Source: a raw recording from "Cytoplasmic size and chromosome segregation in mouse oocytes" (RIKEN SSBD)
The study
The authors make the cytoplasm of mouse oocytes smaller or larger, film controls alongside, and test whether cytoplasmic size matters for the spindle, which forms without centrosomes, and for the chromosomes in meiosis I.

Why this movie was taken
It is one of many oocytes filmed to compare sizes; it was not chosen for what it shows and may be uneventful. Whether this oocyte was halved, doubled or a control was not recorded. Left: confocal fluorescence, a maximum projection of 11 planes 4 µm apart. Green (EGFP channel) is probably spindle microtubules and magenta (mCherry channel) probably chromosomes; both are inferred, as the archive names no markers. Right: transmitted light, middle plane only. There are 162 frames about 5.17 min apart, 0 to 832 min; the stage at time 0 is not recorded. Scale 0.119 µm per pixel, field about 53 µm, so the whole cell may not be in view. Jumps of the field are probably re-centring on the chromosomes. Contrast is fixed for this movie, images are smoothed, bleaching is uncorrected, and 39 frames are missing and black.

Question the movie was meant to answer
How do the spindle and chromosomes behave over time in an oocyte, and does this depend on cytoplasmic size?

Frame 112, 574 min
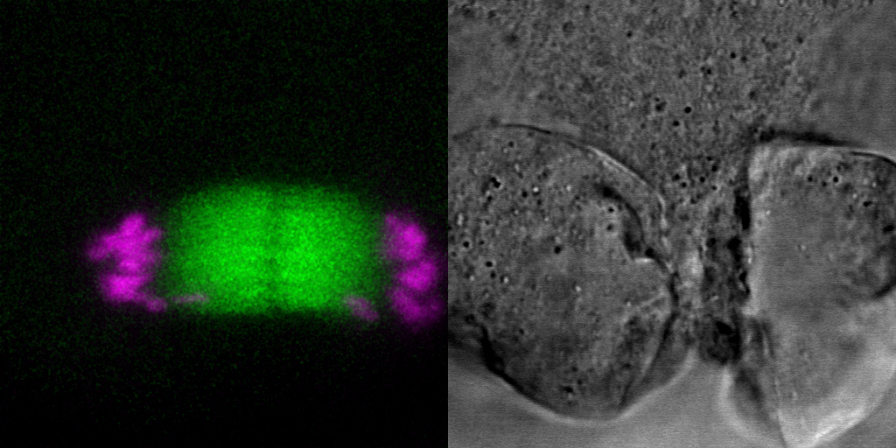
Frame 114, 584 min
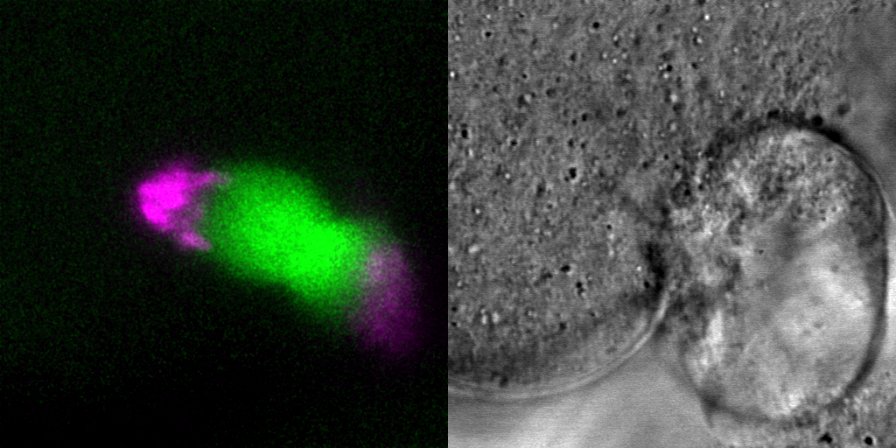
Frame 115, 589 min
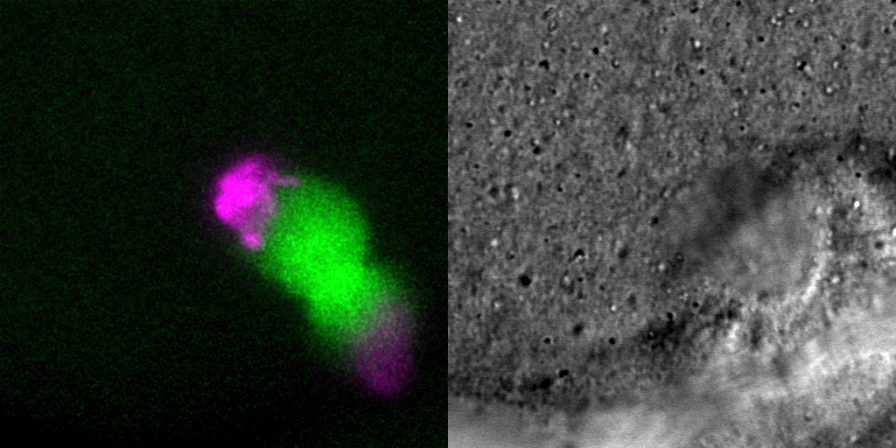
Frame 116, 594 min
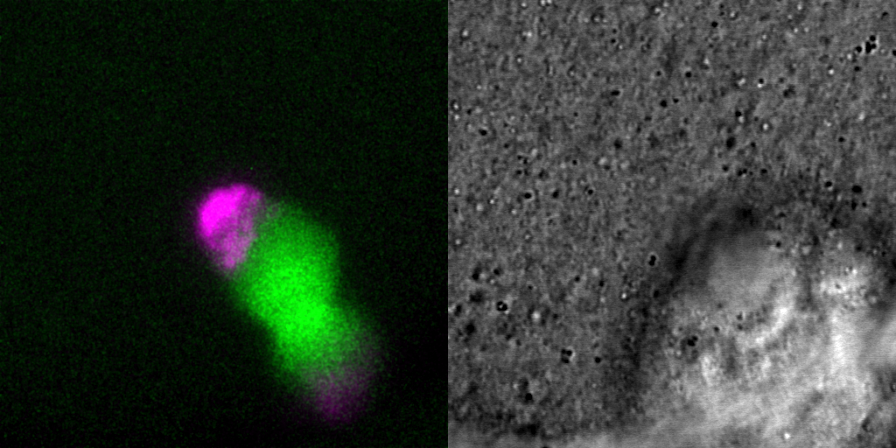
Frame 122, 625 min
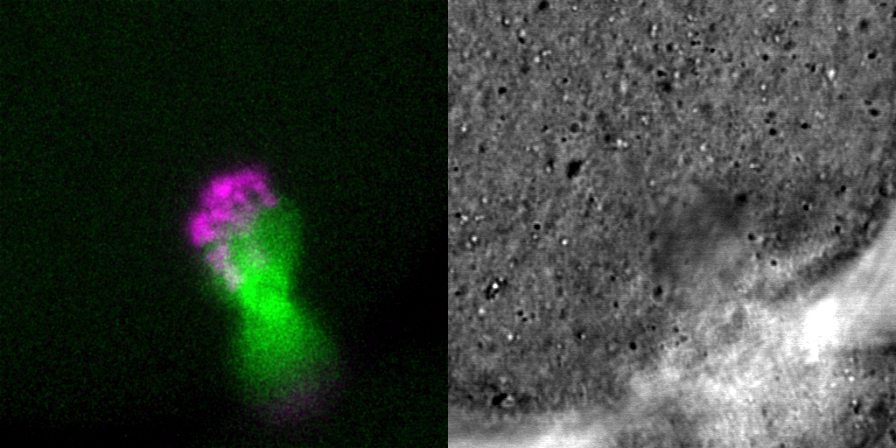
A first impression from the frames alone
Two cortical lobes form at anaphase I, and only the outer one persists. Seen: by 574 min a bordered lobe surrounds each homologue set, with a cleft over the midzone. By 584 min the border of the inner lobe is gone and the outer lobe is a rounded swelling. Known: mouse oocytes usually extrude one small polar body from a perpendicular spindle, and paired protrusions with one retracting are described for meiosis II. Inference: a spindle parallel to the cortex signals from both poles, and contractility picks one lobe late. Which set becomes the egg may then be decided after segregation. A single transmitted-light plane could hide a remaining cleft.

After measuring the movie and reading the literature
Egg's first division bulges twice, keeps one bulge
In two of the three mouse egg cells that we saw enter the first division's chromosome separation, the cell surface bulged over both chromosome sets with a cleft between them, and within about half an hour one bulge was no longer seen while the other became the discarded polar body.

Tests that could not be made come first: there is no membrane or actin marker, no depth information in transmitted light, no treatment label, and spindle-cortex angle at anaphase onset was not measured. Cause and mechanism are therefore untested.

A mouse oocyte normally discards half its homologous chromosomes into one polar body. In two of three oocytes seen to enter anaphase I, the surface stood out over both chromosome sets, with a cleft at the midzone, and later only one lobe was seen. In the main movie, both lobes are present in the first frame after a gap, at 553 min, about 22 and 25 µm across. The inner border is partial at 579 min and gone at 584 min; the outer lobe becomes the polar body. At that moment the spindle axis swings in the image and tilts in depth, and the field recentres, so this movie alone cannot exclude that the lobe left the plane. Single-plane areas also fluctuate: the lost lobe fell, then grew.

The best support is L5, seen in profile. Its cortex is smooth when the sets are already 15 µm apart and has two lobes with a cleft about 7 µm deep one frame later. They last about 35 min; then one becomes smooth egg surface and the other the polar body. Against a simple rotation account, L5's spindle hardly turns in the image; only its relation to the egg outline changes. L19 does not clearly repeat the pattern. L20, with no anaphase seen, keeps a smooth cortex over a near-parallel spindle in the frames viewed.

Could processing have made this? The fluorescence is a projection, so chromosomes may not truly fill each lobe. The outlines are an unprojected single plane, so the lobes are not projection artefacts, but their sizes and disappearance can be affected by plane. Missing frames hide onset in the main movie.

The reading is local furrowing with a bulge on either side, then loss of one. Whether each bulge is actively pushed out, or one bulge is simply dented, is open. When the choice is made is also open: the kept lobe is larger throughout here, but in L5 the lost lobe becomes comparable in size.

Meiosis II is known to make two protrusions and collapse one. In meiosis I, early one-sided furrowing by non-perpendicular spindles is known. What may remain new is the paired lobes in meiosis I, not described in the passages read; the source paper's full text was unavailable.

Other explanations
1) One broad bulge dented by an early one-sided midzone furrow, without active paired protrusion (about 40%, compatible with the same shapes). For: cleft at the midzone; unilateral MI furrowing in PMC6168559. Against: in L5 the cortex was smooth just before and both tips then stand out; but outward movement was not measured against a fixed reference.
2) The inner lobe leaves the imaged plane rather than being resorbed (about 20% for L24, 10% for L5). For: depth tilt and recentring at that moment in both. Against: L5's later outline over the retained set is smooth, and one polar body remains in each.
3) Fold or neighbouring cell (under 5%): in L24 two borders stay over the two sets in all five available frames 108-113; in L5 they are absent before anaphase.
4) Effect of halving/doubling or handling: cannot tell, treatment unrecorded.
5) Which set is retained is settled early: mixed. L24's kept lobe is larger in 3 of 3 frames and L5's kept lobe contains its set by frame 86; but in L5 the lobe later lost is at least comparable in size by frames 88-91, which goes against an early visible decision. Timing of the choice is unresolved.

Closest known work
PMC6168559 (opened), nearest for MI: non-perpendicular spindles furrow about 10 min earlier and only at the near cortex; near-symmetrical cleavage if neither pole protrudes, asymmetric if one pole is anchored (n=13). It notes a dispute over parallel MI spindles rotating after anaphase. Same: division, local furrow, one pole wins. Left as new: paired lobes with one lost in MI, not described in passages read; its movies and figures were not viewed and may show it.
PMC8448345 (opened), nearest for the sequence: in anaphase II two protrusions over the DNA clusters, midzone furrow, rotation, one collapses at 35-45 min. Same shapes and similar duration; different division, with mechanism tested.
PMC3690527 (opened): two Cdc42-GTP protrusions, then one, in activated MII; PB1 emission can occur without Cdc42/N-WASP, so the MII mechanism may not transfer.
PMC7341875 (opened): wide bulges and one-sided furrows in MI after Nampt depletion; controls protrude singly in over 90%.
PMC3179692 (opened): MII cap protrusion and one-sided furrow.
PMC9993042 (opened): MI actin over the proximal pole only, broad in MII.

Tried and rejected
Fold or neighbouring cell: rejected because borders stay over both sets. A parallel metaphase spindle alone makes lobes: rejected in L20 and L5 frame 82, n=2. L19 as a second repeat: rejected. K-means distances after frame 115 in L24 are partly wrong (one set split in two) and not used. 'Late decision not supported' from my first draft was withdrawn as too strong, because L5's lost lobe becomes comparable in size. Not run or not runnable: 3D membrane/actin imaging, spindle-cortex angle at anaphase onset, perpendicular-spindle comparison, size groups (treatment unrecorded), repeat tracing for error of hand measurements.

